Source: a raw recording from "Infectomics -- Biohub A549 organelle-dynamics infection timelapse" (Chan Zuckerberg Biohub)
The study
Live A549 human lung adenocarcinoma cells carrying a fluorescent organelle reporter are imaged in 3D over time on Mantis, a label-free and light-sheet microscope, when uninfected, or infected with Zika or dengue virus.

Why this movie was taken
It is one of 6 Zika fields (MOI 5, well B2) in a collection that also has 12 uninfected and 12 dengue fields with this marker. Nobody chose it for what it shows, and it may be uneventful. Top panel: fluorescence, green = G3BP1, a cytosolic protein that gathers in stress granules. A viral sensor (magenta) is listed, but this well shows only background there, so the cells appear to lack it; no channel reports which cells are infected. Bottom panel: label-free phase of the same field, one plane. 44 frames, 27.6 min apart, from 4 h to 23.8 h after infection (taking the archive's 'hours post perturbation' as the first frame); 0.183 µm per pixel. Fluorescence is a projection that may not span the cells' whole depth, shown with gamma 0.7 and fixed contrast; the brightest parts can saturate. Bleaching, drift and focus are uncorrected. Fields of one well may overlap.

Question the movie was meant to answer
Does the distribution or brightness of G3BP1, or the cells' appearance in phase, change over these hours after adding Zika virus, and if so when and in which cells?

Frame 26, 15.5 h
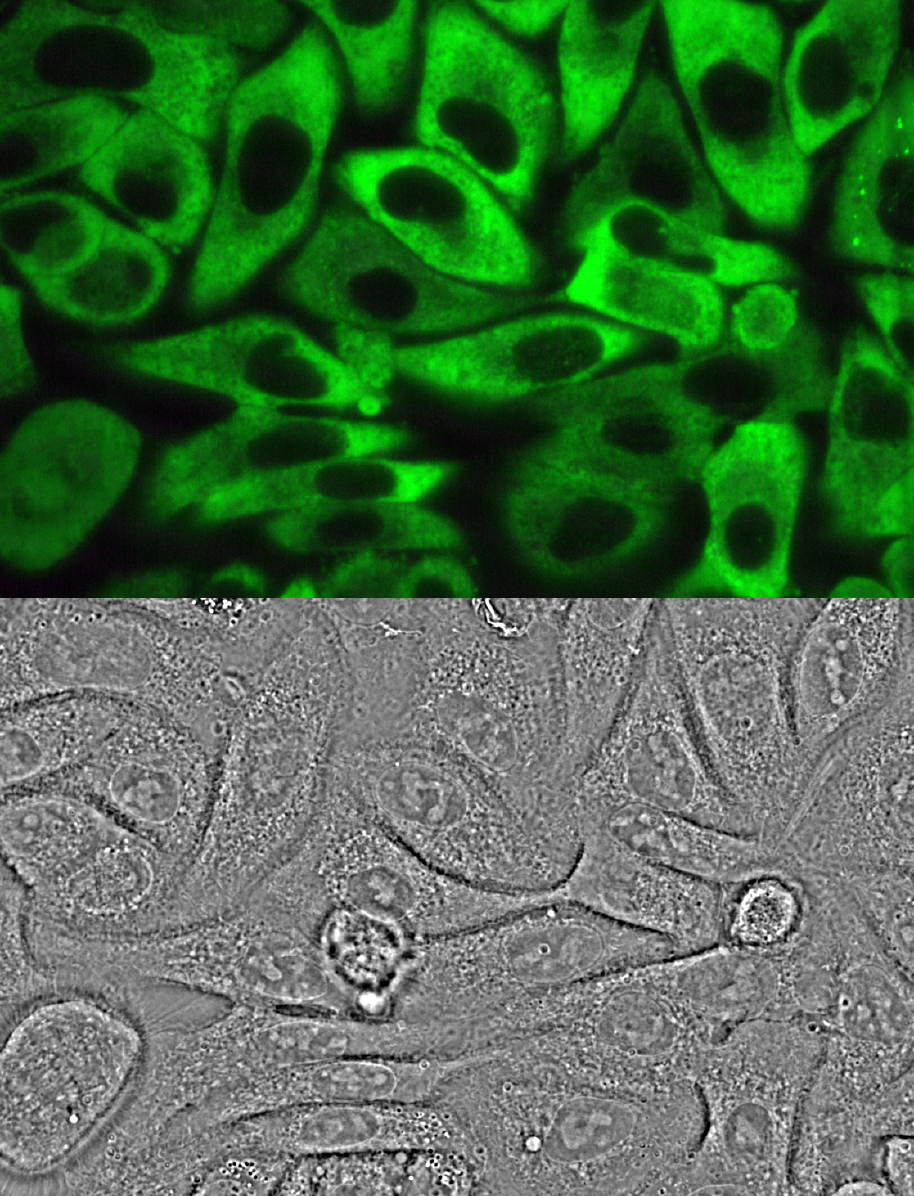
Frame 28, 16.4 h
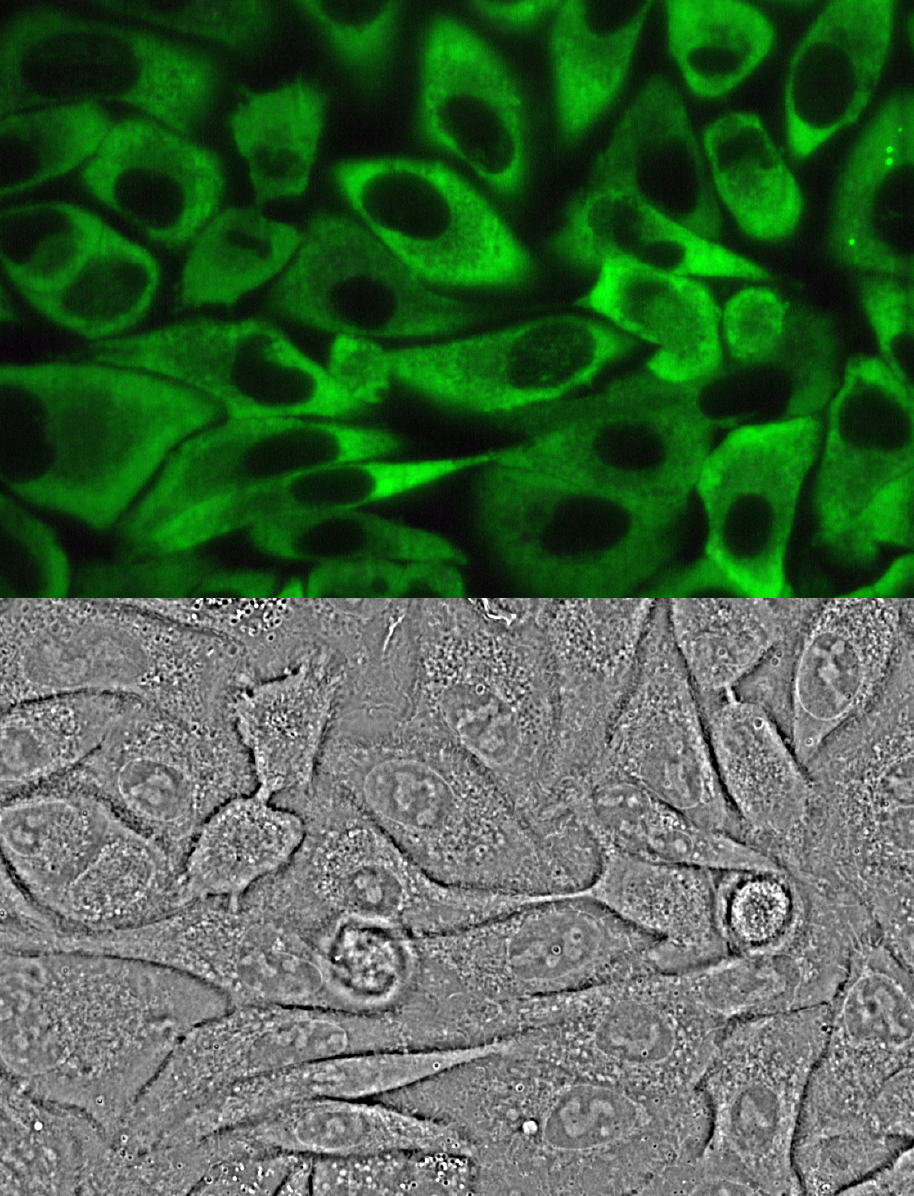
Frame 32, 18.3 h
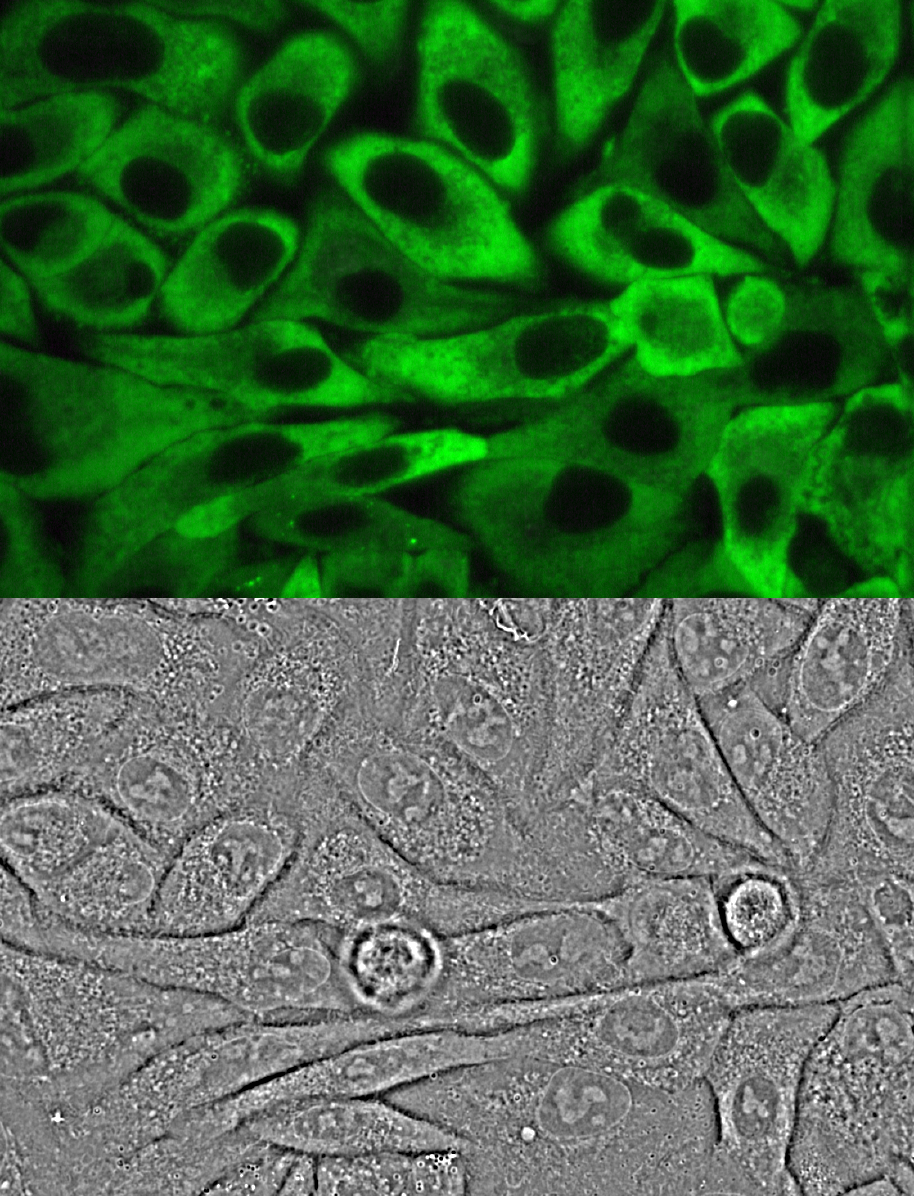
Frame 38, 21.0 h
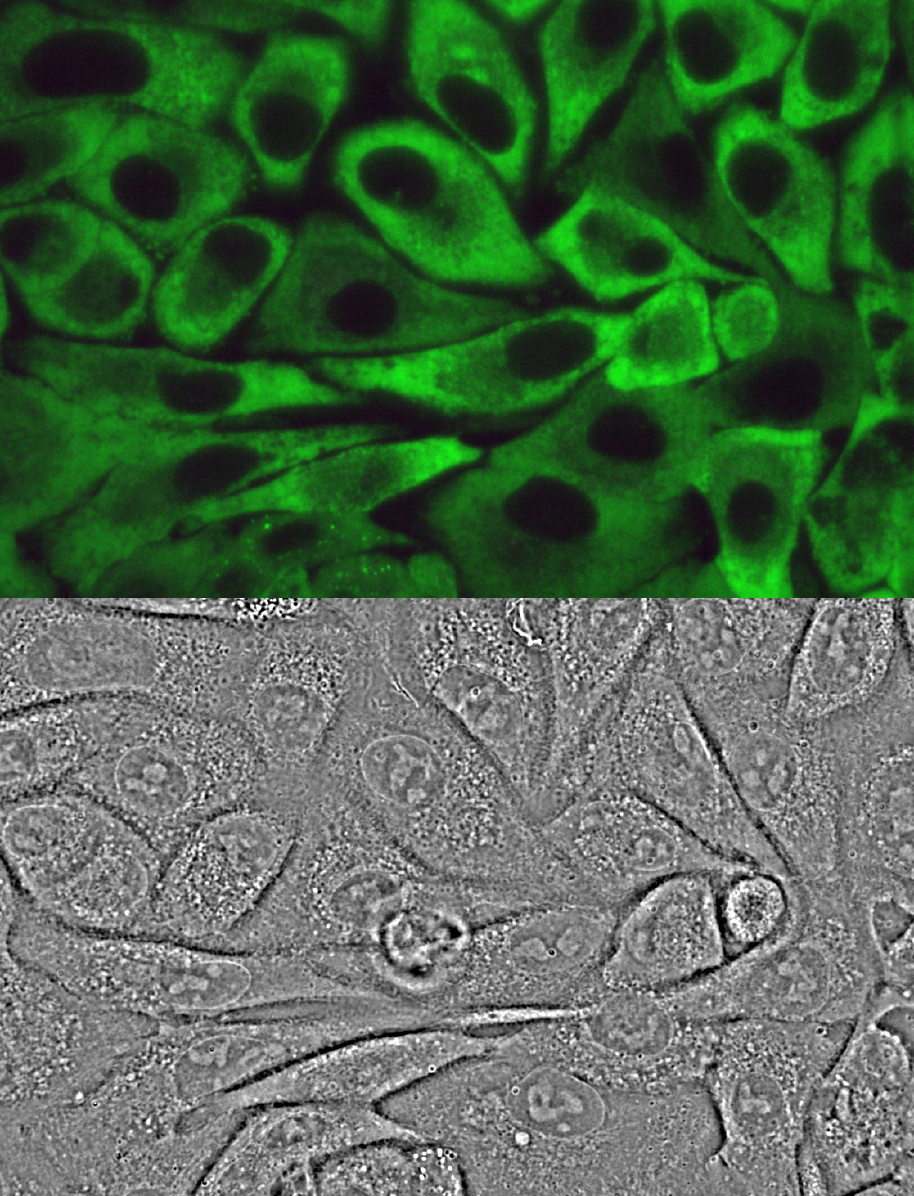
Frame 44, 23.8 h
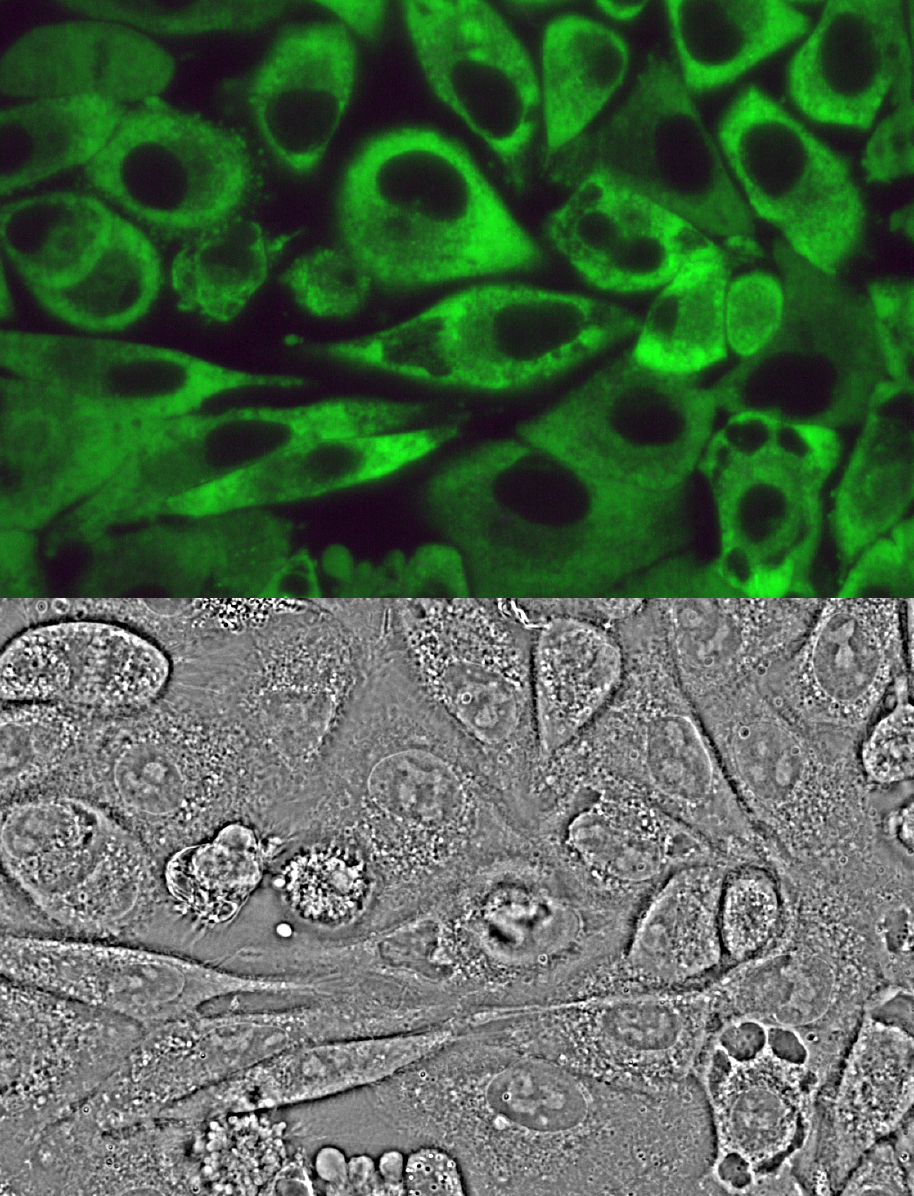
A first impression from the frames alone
Large vacuoles form at the periphery and corners of an attached cell while its nucleus stays central and round. Seen: within about 1.5 h the cell fills with large smooth cavities that exclude G3BP1 and are lucent in phase. They sit mainly at the cell corners and margins, while the nucleus stays distinct and the cell attached. The neighbour shows cavities several hours earlier. Known: Zika can cause ER-derived, paraptosis-like vacuolation, usually described as starting around the nucleus. Inference: the peripheral position is a reason to consider macropinosomes, swollen endosomes or fluid-filled cortical spaces as well as ER, and the neighbour's earlier cavities allow local spread or a shared trigger.

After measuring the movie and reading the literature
Clear cavities swell in Zika-exposed cells
Late in the movie an attached Zika-exposed lung cell fills with clear cavities within about two hours; about nine such cells were seen in three Zika fields of one well and none in two uninfected fields, which fits the already described Zika-induced vacuolation, although neither infection nor the membrane source was tested.

Not tested, and not testable here: whether the vacuolated cells are infected, which membrane bounds the cavities, and whether another Zika well repeats this. A test of my earlier core-boundary idea came out against it, and automatic counting did not separate Zika from uninfected fields.

What is seen: in one attached cell, smooth G3BP1 cytoplasm gives way to small dark spots by frame 40 and to round, phase-lucent cavities from frame 41 that enlarge until the movie ends. Outlined area rises from a baseline of about 30 µm² to 141 µm², and the largest object reaches 29 µm². At frame 44 three holes are as low in G3BP1 as the nucleus or gaps beside the cell, and cytoplasm encloses them. Phase and fluorescence agree over four frames, which argues against focus or display. Fluorescence is a projection of uncertain depth and phase is one plane. Projection could hide thin cytoplasm above or below a hole and blur its depth or first position; it cannot readily create matching holes in the separate phase plane.

Two details of the first reading change. The nucleus stays central but its area falls by about a quarter and it is indented at frame 43. The neighbour's early cavities mostly fade, which does not support spread from it. In another cell a large cavity lasted about 5 h.

By eye and unblinded, about nine cells have clear cavities at frame 44, roughly three in each of three Zika fields; none was seen in two uninfected fields, or clearly in one dengue field. All Zika fields come from one well and may overlap.

Position: in the focal cell cavities tend to be farther from the nucleus than random cytoplasm, but with 4-6 cavities the difference is weak (p = 0.03, 0.14, 0.11). They were no closer to the boundary of the granular region than chance, and that region did not contract. In several other cells a large cavity adjoins a nucleus. A peripheral origin is therefore not established, even as a description of the group.

The simplest explanation, at about 65%, is the known Zika vacuolation, reported as ER-derived and paraptosis-like. Macropinosomes or endosomes (20%) and a well or stress effect (10%) remain open. The nearest opened account is the review PMC6971992; the main primary paper could not be opened. What remains new is only a timed A549 example with G3BP1 exclusion. The record has no paper and does not mention it. Decisive next steps are ER and fluid-phase markers, viral antigen staining, and blind scoring across independent wells.

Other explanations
Macropinosomes or swollen endosomes (methuosis-like), about 20%: for, round lucent fusing cavities, some at the corners; no ruffles or inward movement seen, but 27.6 min sampling could miss them. | Well effect, general stress or phototoxicity independent of virus, about 10%: against, absent in two uninfected fields imaged alike; but those are another well and the record says no vehicle was added, so this cannot be excluded. | Gaps, folds or blebs outside the cell, about 5%: against, enclosing G3BP1-positive cytoplasm in the focal cell; no 3D data to settle it. | Spread from the neighbour: untested; its cavities faded, and other vacuolated cells are not adjacent to the focal cell. | Focus or display artefact: rejected for the focal cell, because two channels agree over four frames.

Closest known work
Nearest opened: PMC6971992 (passages), a review describing time-lapse and EM evidence of extensive ER-derived vacuoles and paraptosis-like death in Zika-infected cells. Same: virus and large cavities. Differs: no A549 G3BP1 and phase movie in the passages read. | PMC9555206 (opened, passages): 88% of Zika-infected neural progenitors vacuole-positive; cites Monel et al. for HeLa, fibroblasts and astrocytes. | PMC7508361 (opened, passages): paraptosis-like vacuolation in Zika-infected myoblasts. | Monel et al. 2017, PMC5470047: attempted, not available; known only through citing papers, so its account of where vacuoles start was not checked. | PMC10754076 (opened, passages): Zika concentrates ER near the nucleus in HeLa; vacuoles not treated in the passages read. | PMC9431523 (opened, passages): Zika in A549, impedance falls from about 24 h; no vacuole passage returned. | PMC7708840 and PMC3118192: abstracts only. What is left as new: a timed two-channel example in A549 cells, with G3BP1 excluded from the cavities.

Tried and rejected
My earlier reading that cavities follow the boundary of a contracting core is withdrawn. Focal cell: mean distance of cavities from that boundary 2.19, 2.66, 1.97 µm against 2.36-2.37 random (p = 0.44, 0.67, 0.32); the textured area did not contract (346, 327, 326, 337, 362, 373 µm² at frames 30, 34, 36, 38, 39, 40). Triangular cell of field_B_2_002001: texture in its apex rose before and during cavity formation (23.6, 31.6, 45.6, 56.9 at frames 31-34), so the core did not simply retract from it; forming cavity edges can also raise texture. Automatic detectors: a check too permissive; a check returned no output; a check flagged halos and dead cells, with 38, 41, 48 hits in Zika fields, 11 and 36 in uninfected and 43 in dengue at frame 44. Dengue clefts looked like gaps or debris.

